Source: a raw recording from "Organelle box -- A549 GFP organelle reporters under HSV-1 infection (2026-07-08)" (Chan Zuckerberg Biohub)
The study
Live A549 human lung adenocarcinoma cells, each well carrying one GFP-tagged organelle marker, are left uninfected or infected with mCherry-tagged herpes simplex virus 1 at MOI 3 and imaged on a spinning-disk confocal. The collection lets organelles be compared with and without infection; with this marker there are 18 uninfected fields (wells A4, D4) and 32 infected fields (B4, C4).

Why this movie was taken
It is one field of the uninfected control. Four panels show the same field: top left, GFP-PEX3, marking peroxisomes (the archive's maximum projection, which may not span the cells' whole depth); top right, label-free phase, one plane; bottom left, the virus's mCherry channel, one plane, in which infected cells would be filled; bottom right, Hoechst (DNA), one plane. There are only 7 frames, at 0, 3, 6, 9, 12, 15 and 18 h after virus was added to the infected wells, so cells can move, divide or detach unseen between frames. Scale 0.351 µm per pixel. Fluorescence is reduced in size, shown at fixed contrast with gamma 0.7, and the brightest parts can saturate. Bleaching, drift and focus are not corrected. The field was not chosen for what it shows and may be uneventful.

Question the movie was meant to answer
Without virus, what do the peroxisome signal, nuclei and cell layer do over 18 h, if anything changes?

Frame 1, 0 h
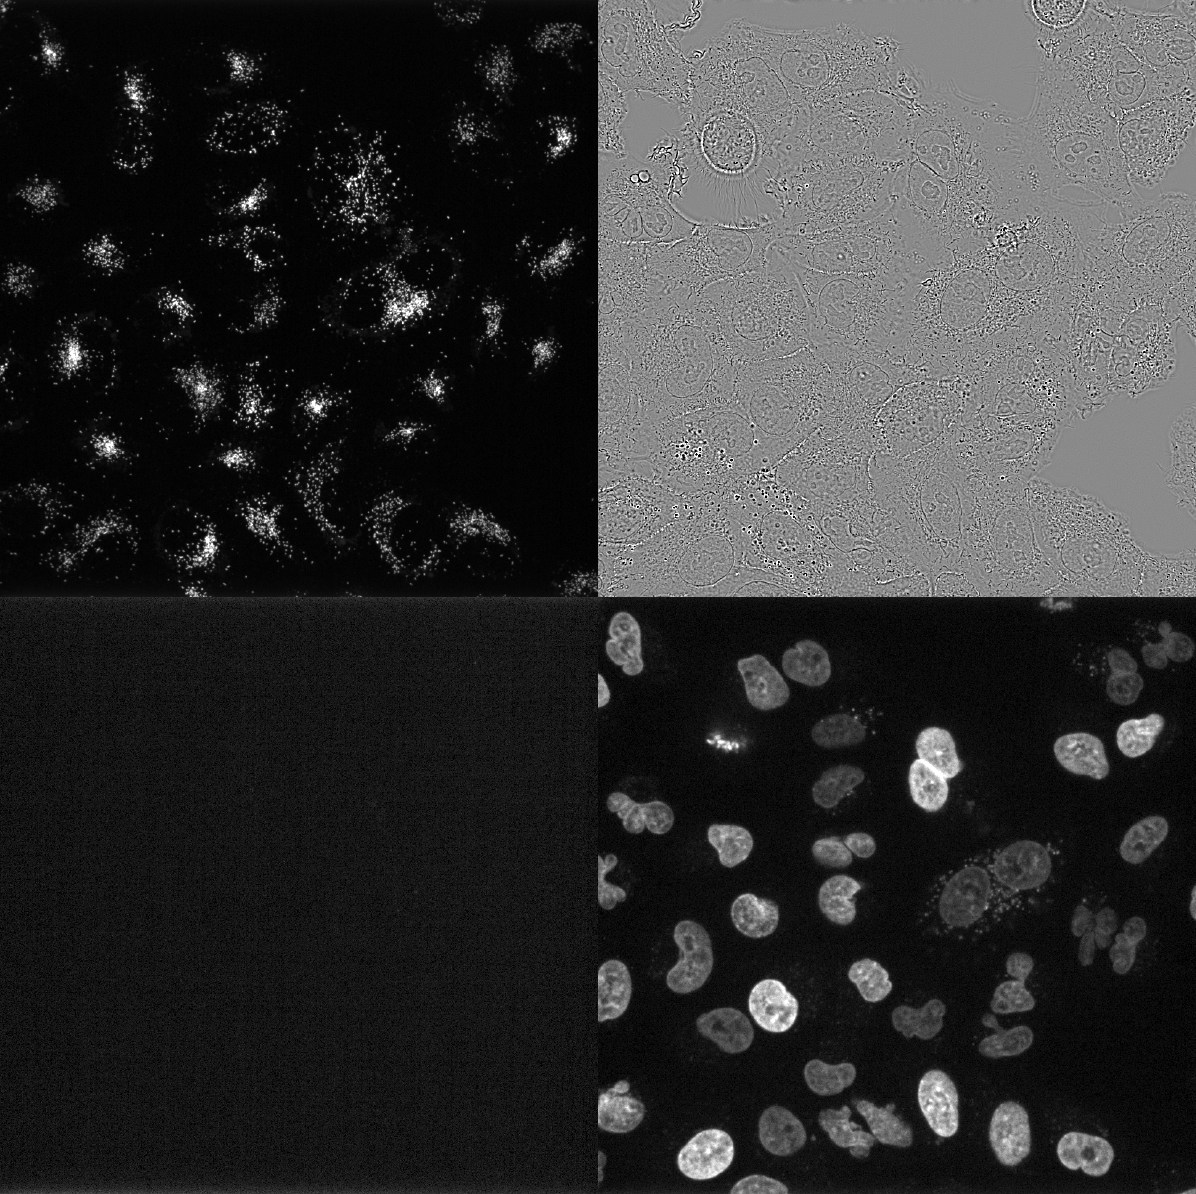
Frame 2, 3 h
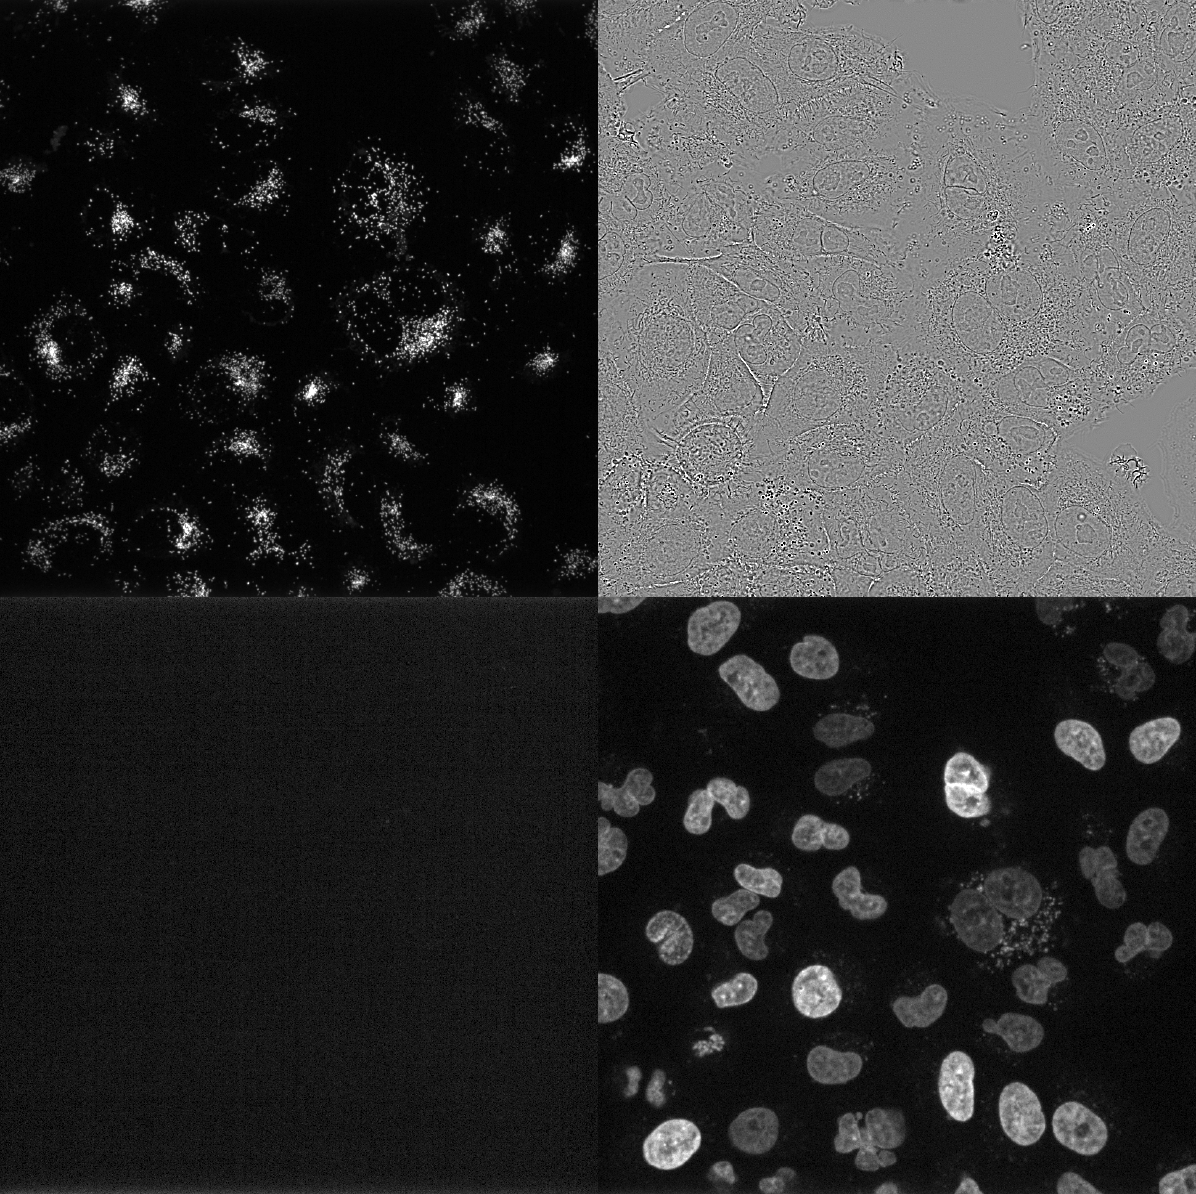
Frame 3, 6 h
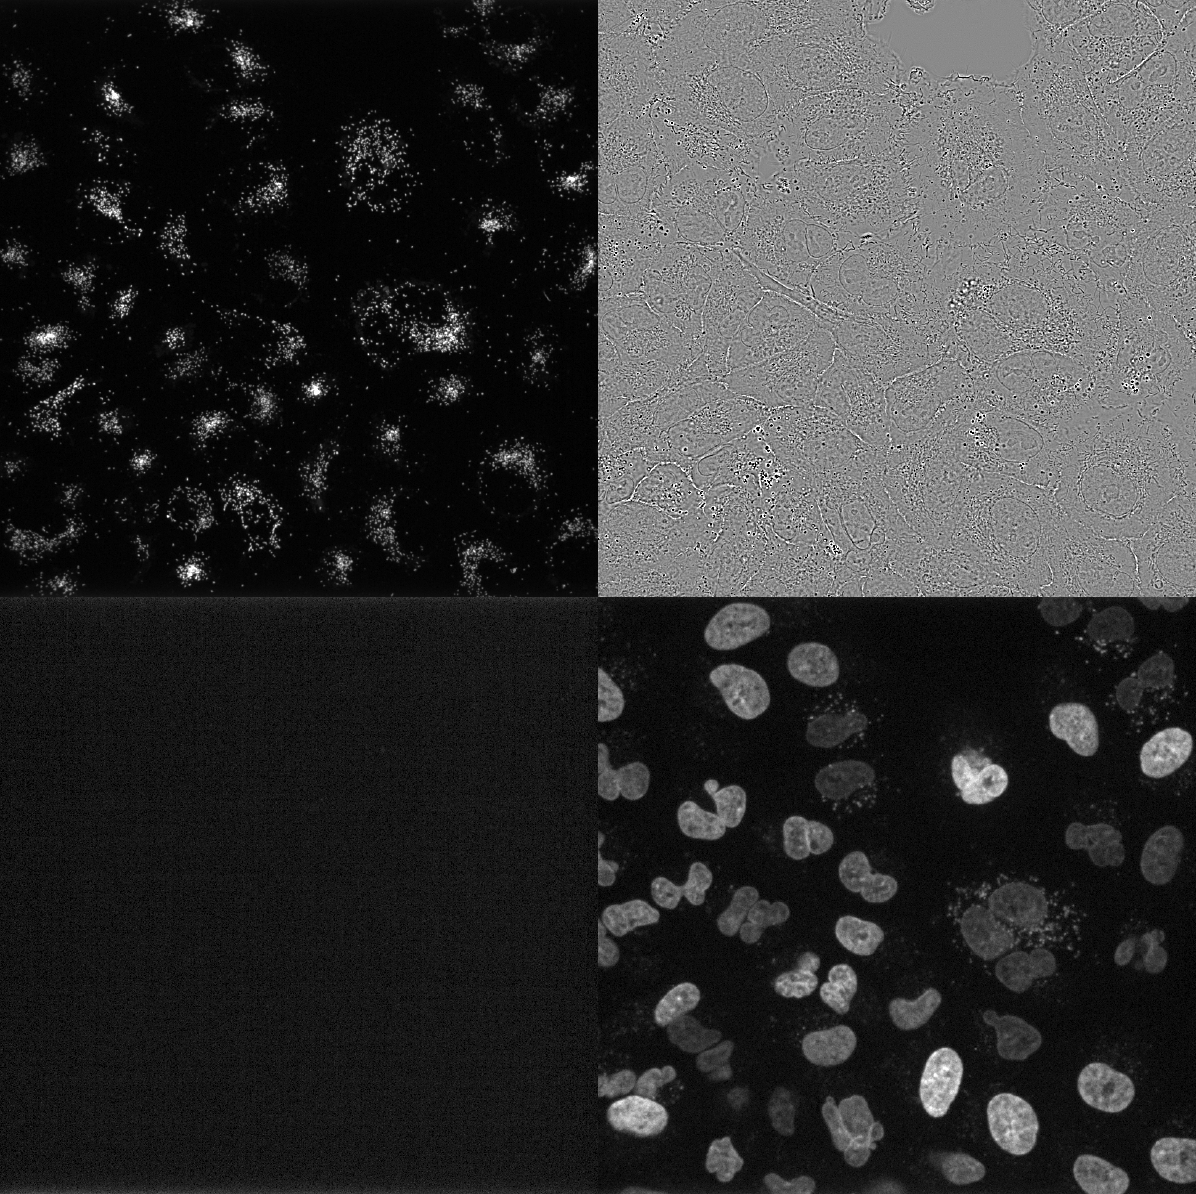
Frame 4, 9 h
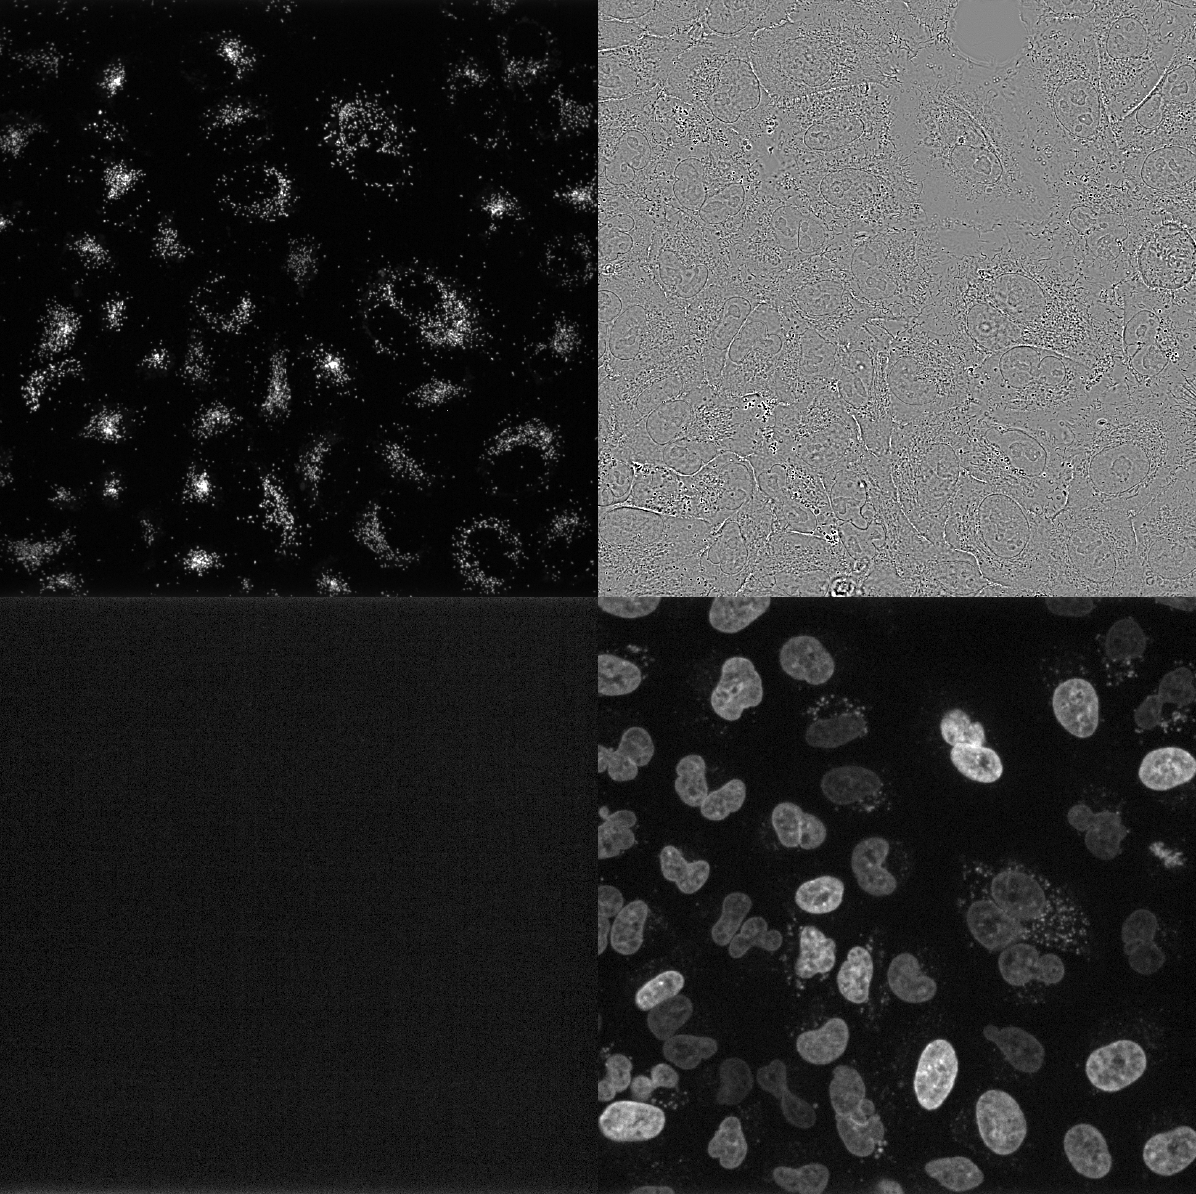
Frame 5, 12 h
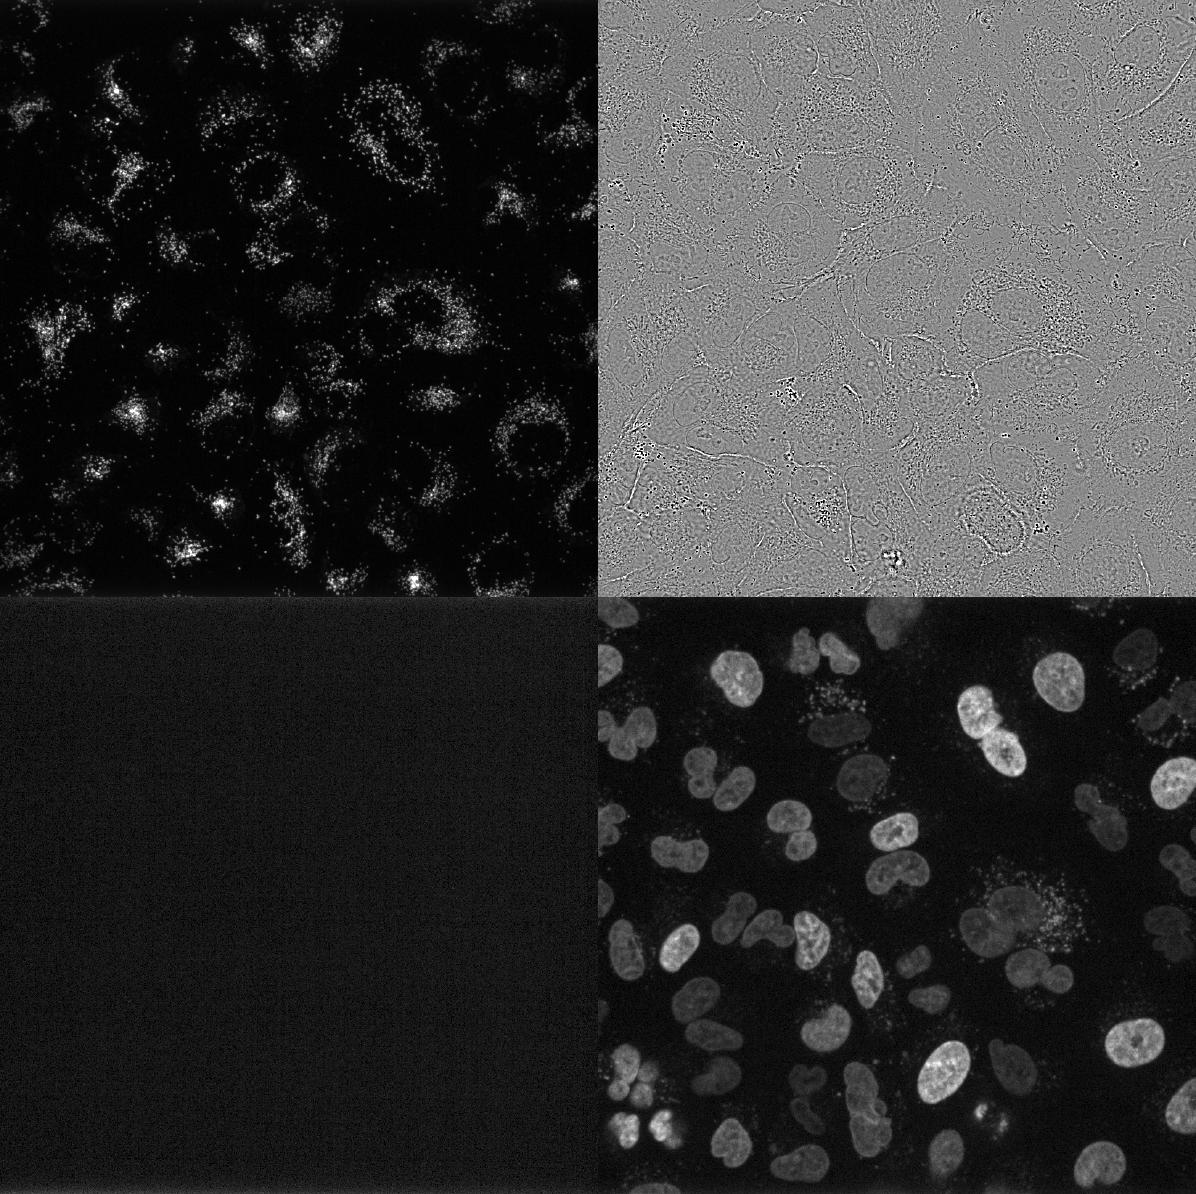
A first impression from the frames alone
Dim nuclei and cytoplasmic Hoechst puncta go together, and the puncta build up as the nuclei fade. Seen: the dimmest nuclei are the ones with Hoechst-positive cytoplasmic puncta. In the large binucleate cell, sparse puncta at 0 h become a dense cloud on one side by 15-18 h; the upper dim nucleus of the stacked pair gains a similar cloud from 12 h. Bright nuclei have almost none. Known: Hoechst is a weak base and an ABCG2 substrate, and A549 cultures contain low-Hoechst cells. Inference: these cells may keep dye out of the nucleus by efflux and lysosomal trapping, perhaps in an enlarged, senescence-like state. Mitochondrial nucleoids, micronuclear DNA or mycoplasma are alternatives. In infected wells, similar puncta could be mistaken for viral or leaked DNA.

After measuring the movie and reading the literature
Blue-channel cytoplasmic dots don't track dim nuclei
In uninfected lung cancer cells, some cells carry small cytoplasmic dots in the DNA-dye channel; dot-rich cells are mostly dim-nucleated in this one field, early on, but mostly not dim (2 of 21 apparent cells) in the other three uninfected fields examined.

The tests that would say what the dots are (lysosome, mitochondrial DNA or mycoplasma stains, an unstained control, an ABCG2 inhibitor) are not available here. The test that is available came out against the general claim: none of three other uninfected fields repeats it.

The dots themselves are real. In this field small spots lie beside several nuclei, well above noise. The large binucleate cell goes unevenly from 38 to 66 dots; most of the gain in signal is in the last frame. The upper stacked cell gains dots by 6 h and has a dense cloud from 12 h. A field-wide rise is clear in two of four uninfected fields and not established in this one.

Nuclear Hoechst fades everywhere, here from a median of 222 to 105, so fading of the named cells is not special; the large cell's nuclei were brighter at 18 h than at 15 h, when dots were most numerous. Dim nuclei did carry more dots at 0 and 3 h in this field (rho -0.53). That survives a higher threshold and, weakly, removal of the large cell (-0.38), but is gone from 9 h. It speaks for the first reader and is kept as a local finding.

Elsewhere, dot-rich cells were in the bright third in 13 of 21 linked cells and the dim third in 2, against 2 and 5 of 9 here. Only A_4_0 shows a significant reversal at the main threshold. Planted spots were recovered equally near dim and bright nuclei. By eye the dots in bright cells are often fainter and more spread, so two kinds of dot remain possible.

Could the data format produce this? Hoechst is a single plane, so nuclei and dots can move in and out of focus; a blurred frame lowers the median nearly threefold. Display gamma was undone and nuclear saturation only limits the brightest ranks. Focus could add to fading and noisy counts, but not easily to sharp dim nuclei beside sharp bright ones.

Dots do not follow PEX3-GFP. A tiny red excess in three of four fields leaves autofluorescence or a dye tail open. Endolysosomes are a guess; weak fluorescence of protonated Hoechst argues against simple trapping. A general senescence-like state is disfavoured by two probable, unwitnessed divisions.

Low-Hoechst A549 cells are known (PMC2234429). What remains is practical: uninfected cells have such dots, so similar dots in infected wells need not be viral or leaked DNA.

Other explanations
1. Efflux plus lysosomal trapping dims nuclei (first reader). For: early main link; ABCG2-high low-Hoechst A549 cells are known. Against: 0 of 3 repeats; only 2 of 21 dot-rich cells elsewhere dim. About 10% as a general rule, 20% for the main-field cells.
2. Senescence-like state. For: large binucleate cell. Against: 2 probable divisions of dotted cells, one dim, one bright, each with 3 h gaps. Not excluded for the large cell (about 15%).
3. Autofluorescent lysosomes. For: tiny mCherry excess at dots in 3 of 4 fields (main median 1.07, CI 0.80-1.42, vs -0.14; z 8). Against: absent in A_4_1, no stronger at brighter dots in main. About 25% contribution; a dye tail is equally possible.
4. Mitochondrial nucleoids. Spread-out faint dots in bright cells fit this better than tight clusters do. About 15%, untested.
5. Mycoplasma. Against: clustered by the nucleus in some cells. About 5%, untested.
6. Single focal plane. A_4_1 median reads 101 when blurred and 292 at 3 h; dots can also enter or leave the plane. About 25% contribution to frame-to-frame counts and dimming; sharp dim nuclei beside sharp bright ones argue against it being all.
7. PEX3 bleed-through: not supported; GFP z 0.1 in main, 1.3-1.9 elsewhere.

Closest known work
Nearest opened: PMC2234429 (passages), A549 side population sorted by Hoechst, ABCG2 up 2.5-fold. Same: low-Hoechst A549 cells. Differs: flow cytometry, no dots. What is left as new: only a description that dots and nuclear dye are not consistently linked in 4 fields.
PMC3756282 (opened, passages): 10-18% side population in cisplatin-resistant A549/DDP, Hoechst extrusion; no imaging of dots.
PMC7674423 (opened, passages): pH-dependent Hoechst fluorescence; bacteria and liposomes; bears against bright acid-trapped dye.
PMC4359223 (opened for 'Hoechst' only): lysosomal trapping of weak-base drugs; Hoechst as a nuclear stain.
PMC11468280 (opened, keywords): live Hoechst imaging; no lysosome passage matched.
PMC3599614 (opened, passages): Hoechst called specific for nuclear chromatin, 6 h, neurons.
PMC3187808 (opened, no match for lysosome or cytoplasm). PMC5595809 (opened, no Hoechst/DAPI match).
PMC3329466, PMC3025911 (not opened): ABCG2-rich extracellular vesicles concentrating drugs.

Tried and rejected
Low-threshold (12) counts: too sensitive to noise and nuclear halos. A first plateau segmentation counted spots inside bright nuclei and was replaced with masks that, if anything, remove dots around bright nuclei. Automatic tracking of the large cell merged it with its cloud; hand-placed discs used. Per-frame colocalisation was too noisy; pooled. My earlier claim that dots rise in every field was dropped after bootstrapping: clear in 2 of 4. Counting nucleus-frames was replaced by linked cells; linking is by distance only and can split one cell. Literature searches found no direct match.

